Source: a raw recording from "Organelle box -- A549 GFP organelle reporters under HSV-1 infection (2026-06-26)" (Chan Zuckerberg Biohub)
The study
Live A549 human lung adenocarcinoma cells, each well carrying one GFP-tagged organelle marker, are left uninfected or given mCherry-tagged herpes simplex virus 1 (HSV-1) at MOI 3 and imaged on a spinning-disk confocal every 3 h.

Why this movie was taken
It is one of many fields collected to follow organelle reporters with and without infection; it was not chosen for what it shows. This field is from infected well B6; uninfected controls with the same marker are in well A6. Top left: GFP-tagged CLTA (clathrin-coated vesicles), maximum projection that may not span the cells' whole depth. Top right: label-free phase reconstructed from brightfield, one plane. Bottom left: the virus's mCherry, which fills infected cells, one plane. Bottom right: Hoechst (DNA), one plane. Seven frames at 0, 3, 6, 9, 12, 15 and 18 h after virus was added; 0.352 µm per pixel. Fluorescence is shown at fixed contrast with gamma 0.7, and the brightest parts can saturate. Bleaching, drift and focus are uncorrected. Cells can move, divide or detach unseen between frames.

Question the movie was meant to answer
Do the clathrin reporter, cell shape, nuclear DNA stain and viral mCherry signal change over 18 h after virus is added, and if so how, when and in which cells?

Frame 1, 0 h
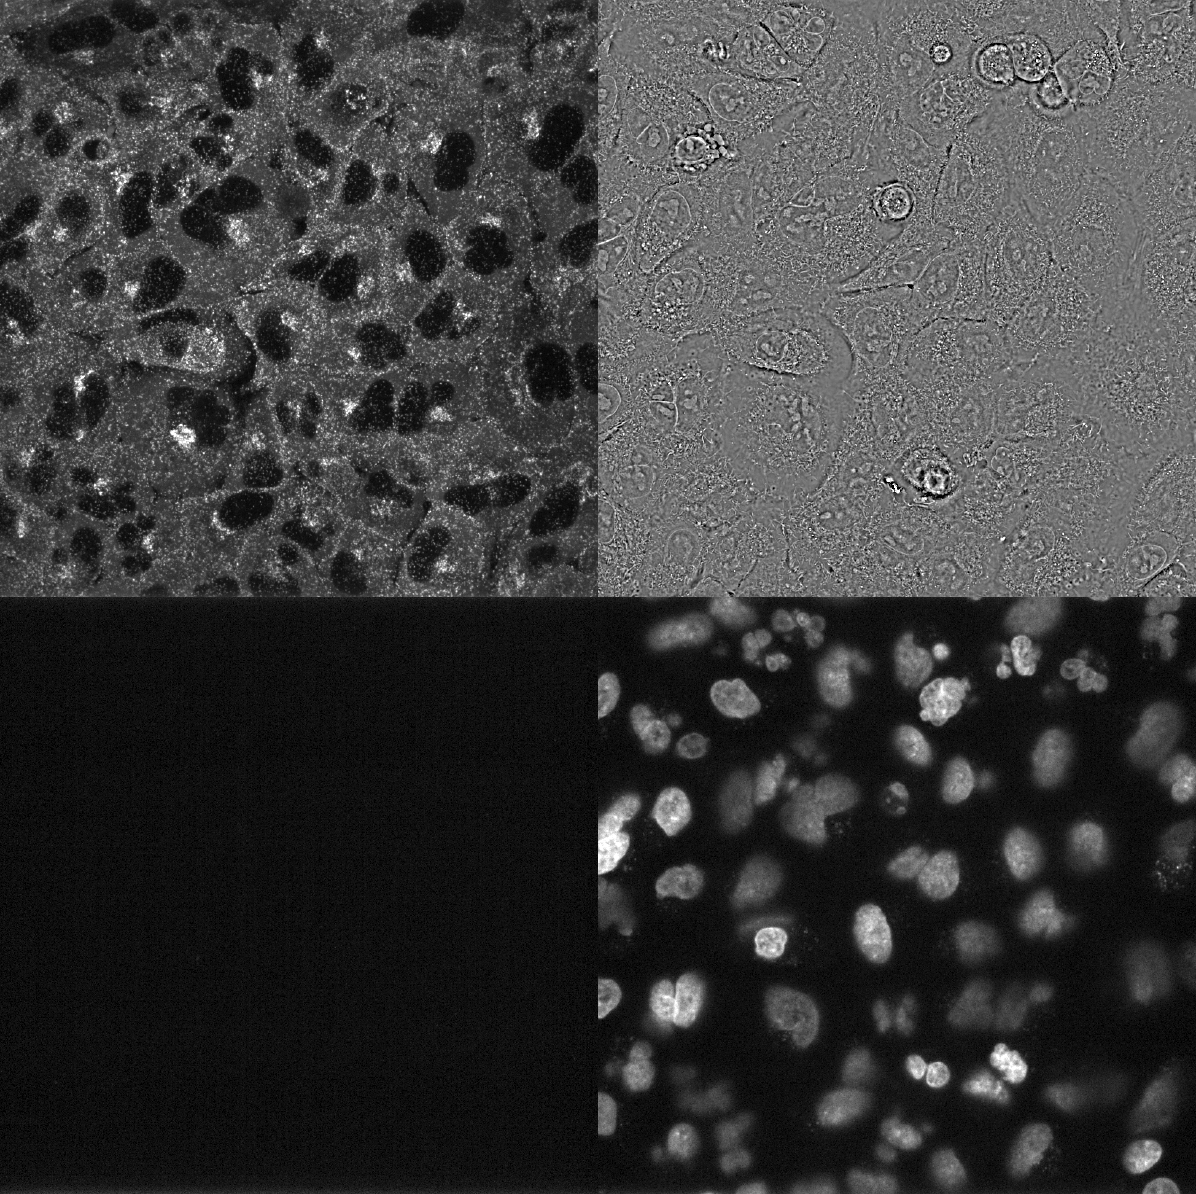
These A549 cells form a nearly continuous epithelial sheet, in which clathrin shapes membrane into coated vesicles. CLTA, a clathrin light chain, marks two working pools: fine puncta scattered through each cell, probably coated pits and vesicles at or near the plasma membrane plus some endosomes, and a dense cluster beside many nuclei, where trans-Golgi and endosomal carriers usually form. The diffuse haze between puncta is probably unassembled clathrin along with out-of-focus coats, and the nuclei exclude the reporter.

HSV-1 delivers its DNA to the nucleus, transcribes and replicates it there, and in other studies displaces host chromatin and acquires its final envelope from trans-Golgi or endosomal membranes. The experiment therefore asks whether infection reorganises the clathrin pools, nuclei and cell shape.

At 0 h no cell shows mCherry above background, as expected before viral genes have been expressed; this does not tell us which cells have taken up virus. Most cells are flat and spread, with a few rounded ones that could be mitotic, dying or loosely attached. Many nuclei are smooth ovals, but others are already lobed, clustered or split into small bodies, probably reflecting earlier faulty divisions. Those irregular nuclei are a baseline feature and cannot later be credited to the virus by themselves.

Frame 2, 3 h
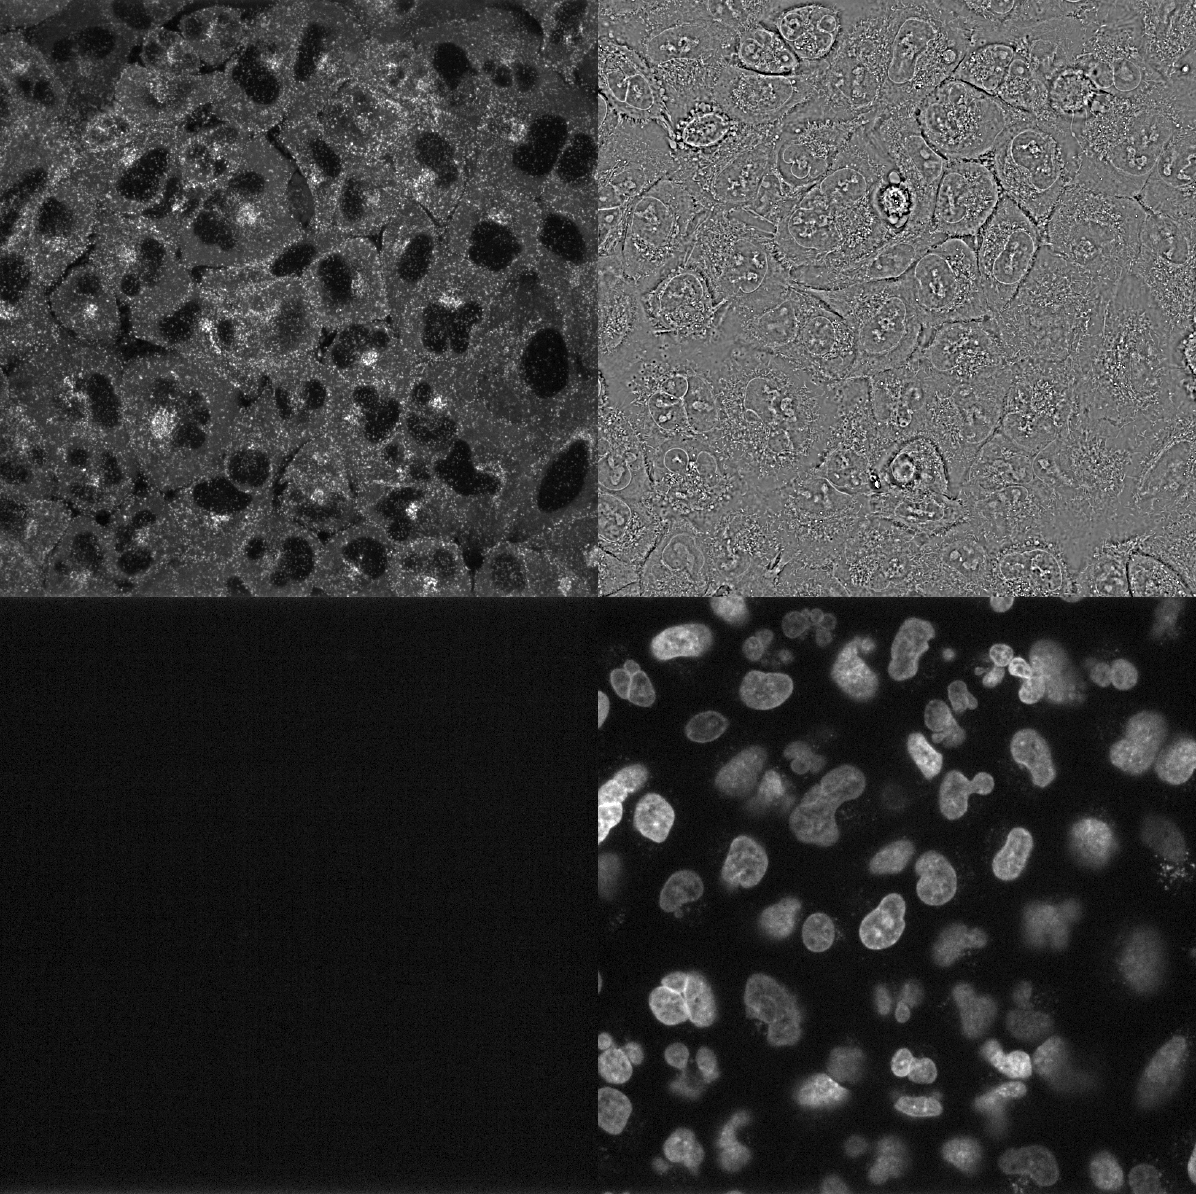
The virus is still silent by this reporter at 3 h: no cell shows mCherry above background. In other studies HSV-1 has usually entered and begun immediate-early transcription by now, so this absence fits the delay before enough reporter protein builds up and does not mean the cells are uninfected.

Clathrin keeps both pools, with scattered puncta and clusters beside many nuclei, so no infection-specific reorganisation is evident. The sheet still covers about 96% of the field, but several neighbouring cells now have sharper borders and narrow clathrin-free gaps between them, suggesting mild edge retraction. Uninfected cells, which started sparser, spread into free space over the same three hours, so this loosening may already reflect exposure to virus. Meanwhile the rounded pair seen at 0 h has flattened or left, with lobed nuclei remaining there. Two abnormal cells persist from 0 h: a small rounded one whose DNA was already fragmented, and a blebbing one at the upper left. Both are probably dying independently of viral replication.

Nuclear rims look crisper probably because more nuclei lie near the focal plane, so this is not evidence of viral chromatin rearrangement.

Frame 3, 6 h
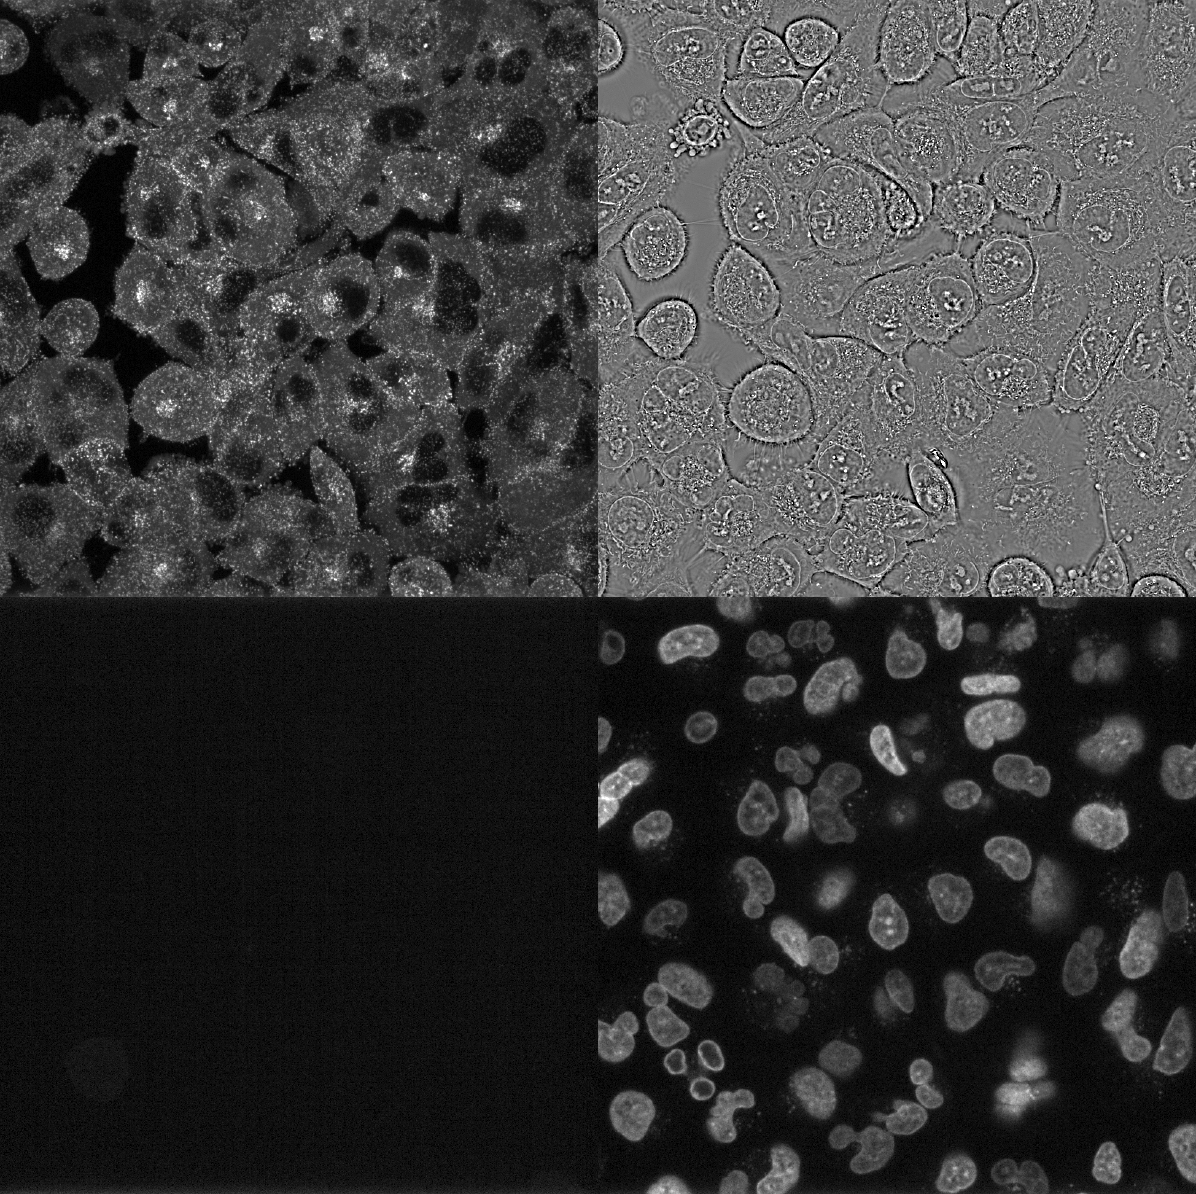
The first cell to express the virus's mCherry clearly is also the one whose nuclei look most remodelled. Faint mCherry fills one contracted cell at the lower left, and its three small nuclei, evenly stained though partly out of focus at 3 h, now have bright DNA rims around dim interiors. This fits viral replication compartments pushing host chromatin to the nuclear edge, as described in other HSV-1 studies (PMC6832731), although early death could also marginate chromatin. Two other cells, one at the lower edge and one in the upper half, are only just above background. A rounded cell at the left edge has a rimmed nucleus without detectable mCherry, so chromatin change may precede visible reporter.

The sheet's loosening has accelerated: many cells without detectable mCherry have pulled in and rounded, opening cell-free lanes, mainly on the left, over about 8% of the field. Uninfected cells spread and close gaps over the same period, so infection is the likelier cause, probably through weakened adhesion and actin remodelling. Most cells keep clathrin puncta and juxtanuclear clusters, but the first positive cell holds coarse puncta scattered throughout. The brighter look in rounded cells probably reflects thicker cytoplasm projected together.

The upper-left blebbing cell, present since 0 h, is unchanged and still lacks mCherry. Most other nuclei remain evenly stained.

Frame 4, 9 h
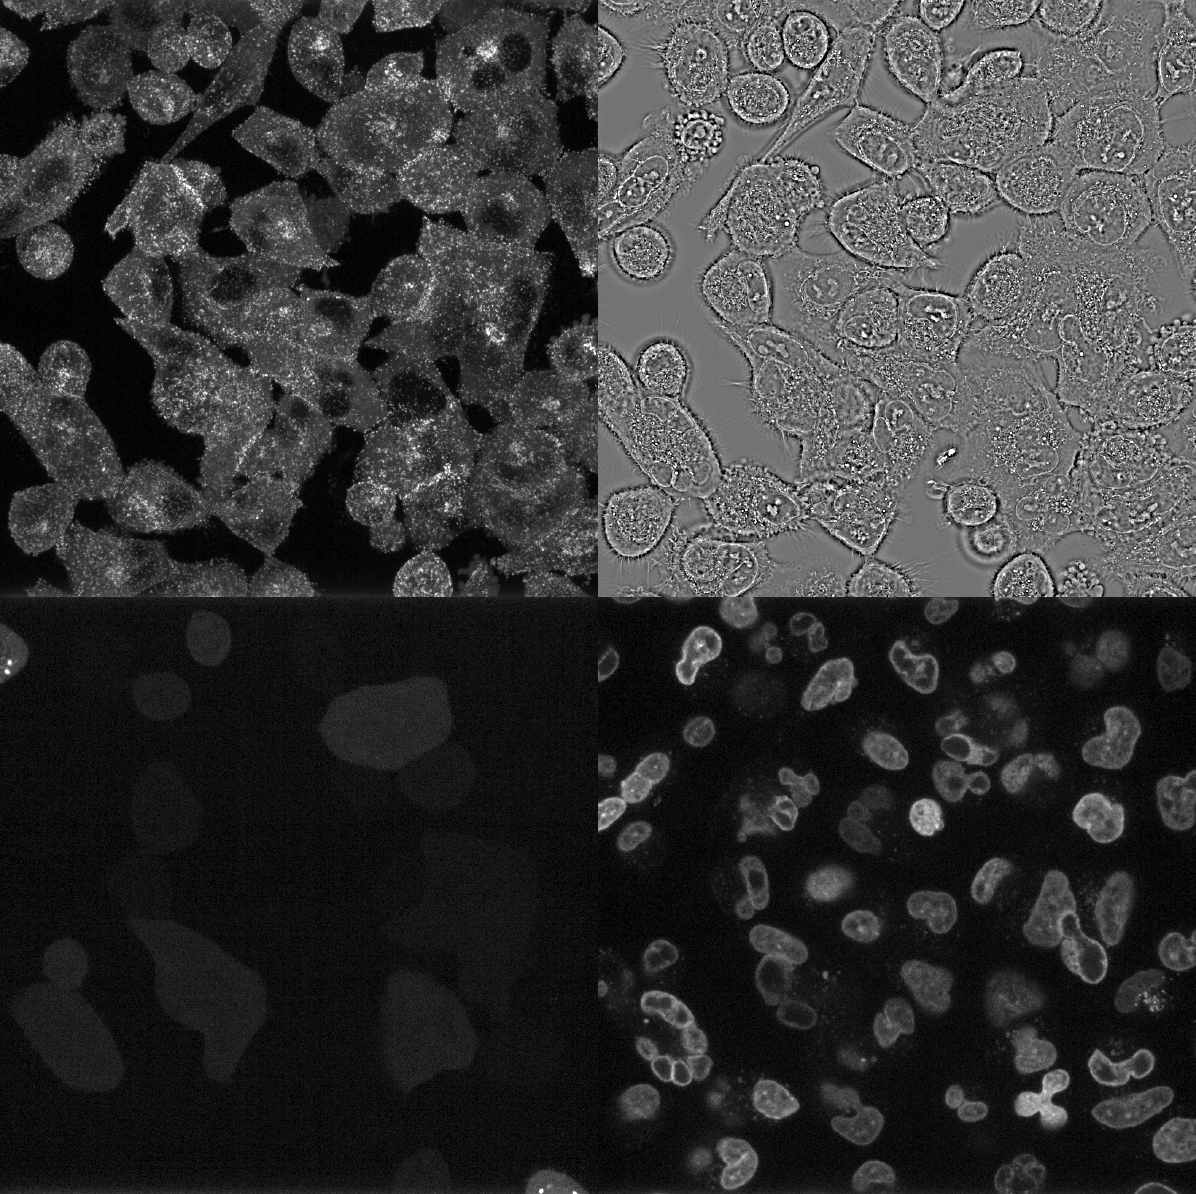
Viral gene expression has spread from a few cells to nearly twenty, about a third of them barely above background. A cell at the lower left that was already round at 6 h is now positive, so shape change can precede detectable reporter; its equally round neighbour above remains negative.

Below it, a large mCherry-positive cell encloses a ring of six or more nuclei, each with a bright DNA rim and dim interior. The first positive cell, with three nuclei, and its three-nucleus neighbour occupied this place, and the new cell carries one even mCherry level, so they may have fused, as HSV-1 glycoproteins can drive; the fusion itself went unseen. Similar nuclei elsewhere, some without mCherry, strengthen the case for expanding replication compartments, since almost no uninfected nuclei look this way.

Clathrin begins to change in some cells. This multinucleate cell and the elongated cell beside it carry scattered puncta without a compact juxtanuclear cluster, probably as trans-Golgi and endosomal membranes disperse. Other positive cells keep their clusters, and the number of compact clusters across the field has barely fallen. Puncta also line several cell contacts, which could be carriers directed to junctions or simply overlapping edges. The sheet keeps retracting, leaving about a quarter of the field bare.

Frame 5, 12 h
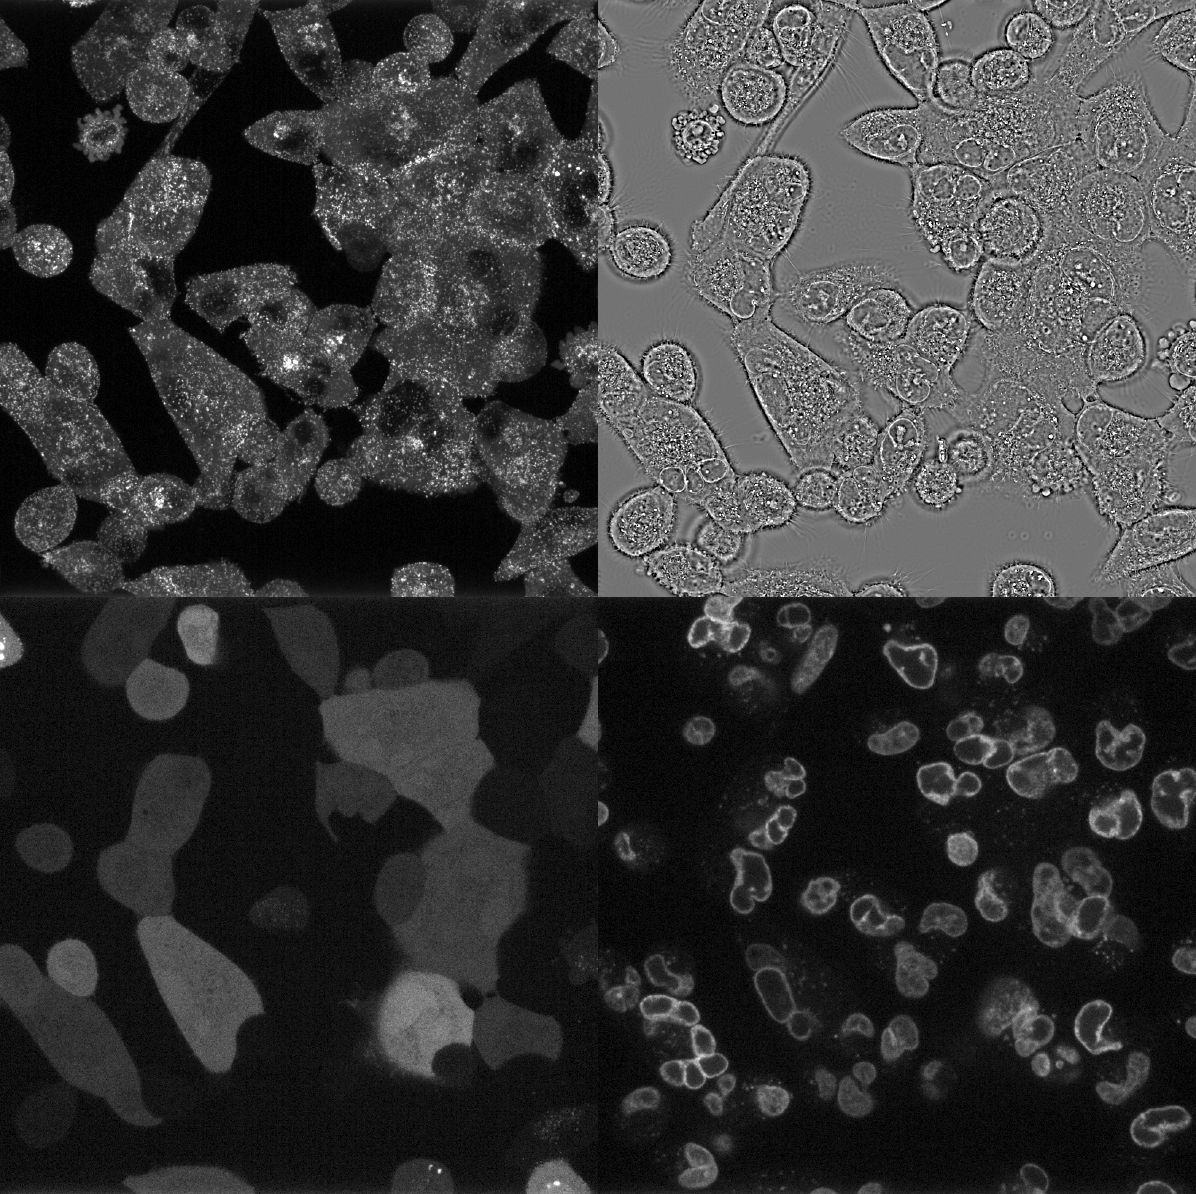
Viral gene expression is now both stronger and more widespread: most cells positive at 9 h have brightened several-fold, and neighbours that were dark then now make mCherry, bringing the total to about thirty, some only faintly. Levels still differ between touching cells, as expected if infections are staggered or progress at different rates. The wedge-shaped cell left of centre and the multinucleate cell matched at 9 h, but the first has since brightened about sixfold and the second about threefold.

In the upper right, a positive cell and its formerly dimmer neighbour now share nearly the same mCherry level. A clathrin-lined edge still runs between them, so the neighbour has probably caught up through its own expression, and mixing of cytoplasm is not shown.

More nuclei have thin DNA rims around dim interiors, including the long oval one in the wedge-shaped cell, consistent with advancing replication compartments. The ring of nuclei at lower left has rearranged into a crooked chain.

Clathrin disorganisation follows expression only loosely. Many positive cells carry scattered, coarser puncta, and several dark or barely positive cells keep compact juxtanuclear clusters, but the brightest cell, at the lower right, and the upper-right positive cell also retain clusters. The remaining islands keep retracting, leaving about a third of the field bare.

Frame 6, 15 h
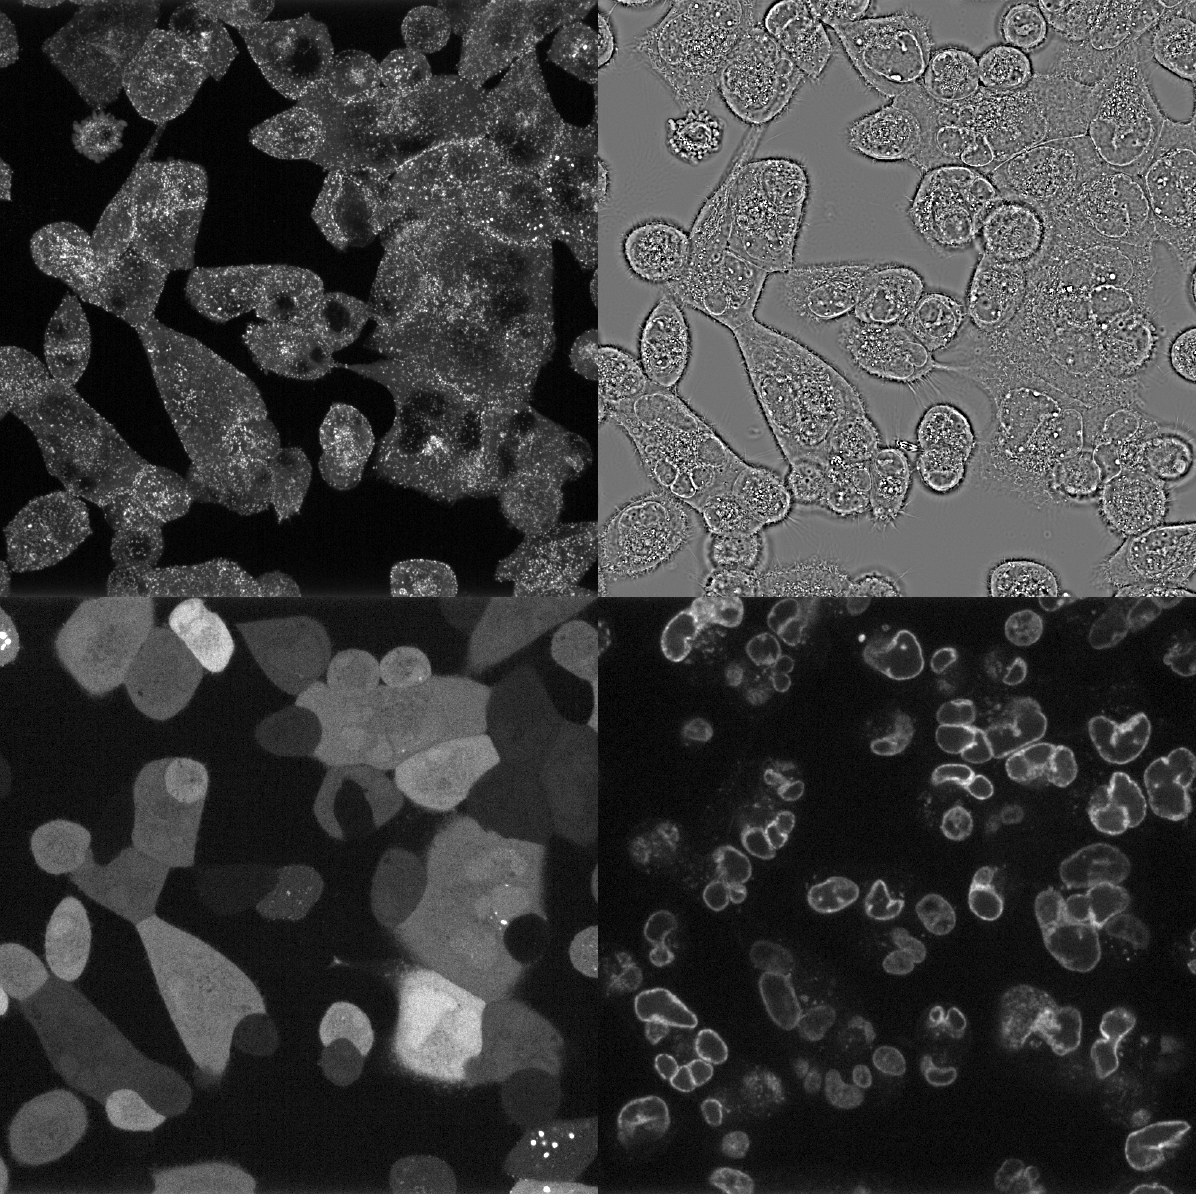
Viral gene expression is now late in leading cells and still starting in others. The brightest cells at the lower right and upper left roughly doubled their mCherry, the wedge-shaped cell left of centre rose by about 60%, and previously dark neighbours joined them. The multinucleate lower-left cell has almost levelled off. In the upper right, the neighbour that had caught up now exceeds the cell beside it across a sharp edge, as expected if the two express independently. A few cells also gain bright mCherry specks, perhaps reporter aggregates or lysosomal protein.

More nuclei have thin DNA rims around dim interiors, and several in the right-hand island look swollen, consistent with expanding replication compartments; nuclei enlarge at 12–16 h in other HSV-1-infected cells (PMC6832731). In two large cells there, nuclei hold about a quarter more mCherry than the surrounding cytoplasm.

Clathrin disperses further, with roughly a third of the compact clusters lost in this interval. Those in the barely positive central cells have broken up and those in the upper-right cell have loosened, whereas the brightest lower-right cell keeps its cluster. Trans-Golgi and endosomal membranes are probably scattering, evidently even at low reporter levels.

Below the upper island, a positive cell now curves around a rounded, clathrin-poor neighbour that has its own small nucleus and no clear mCherry. Retraction has stopped, and the islands stay attached.

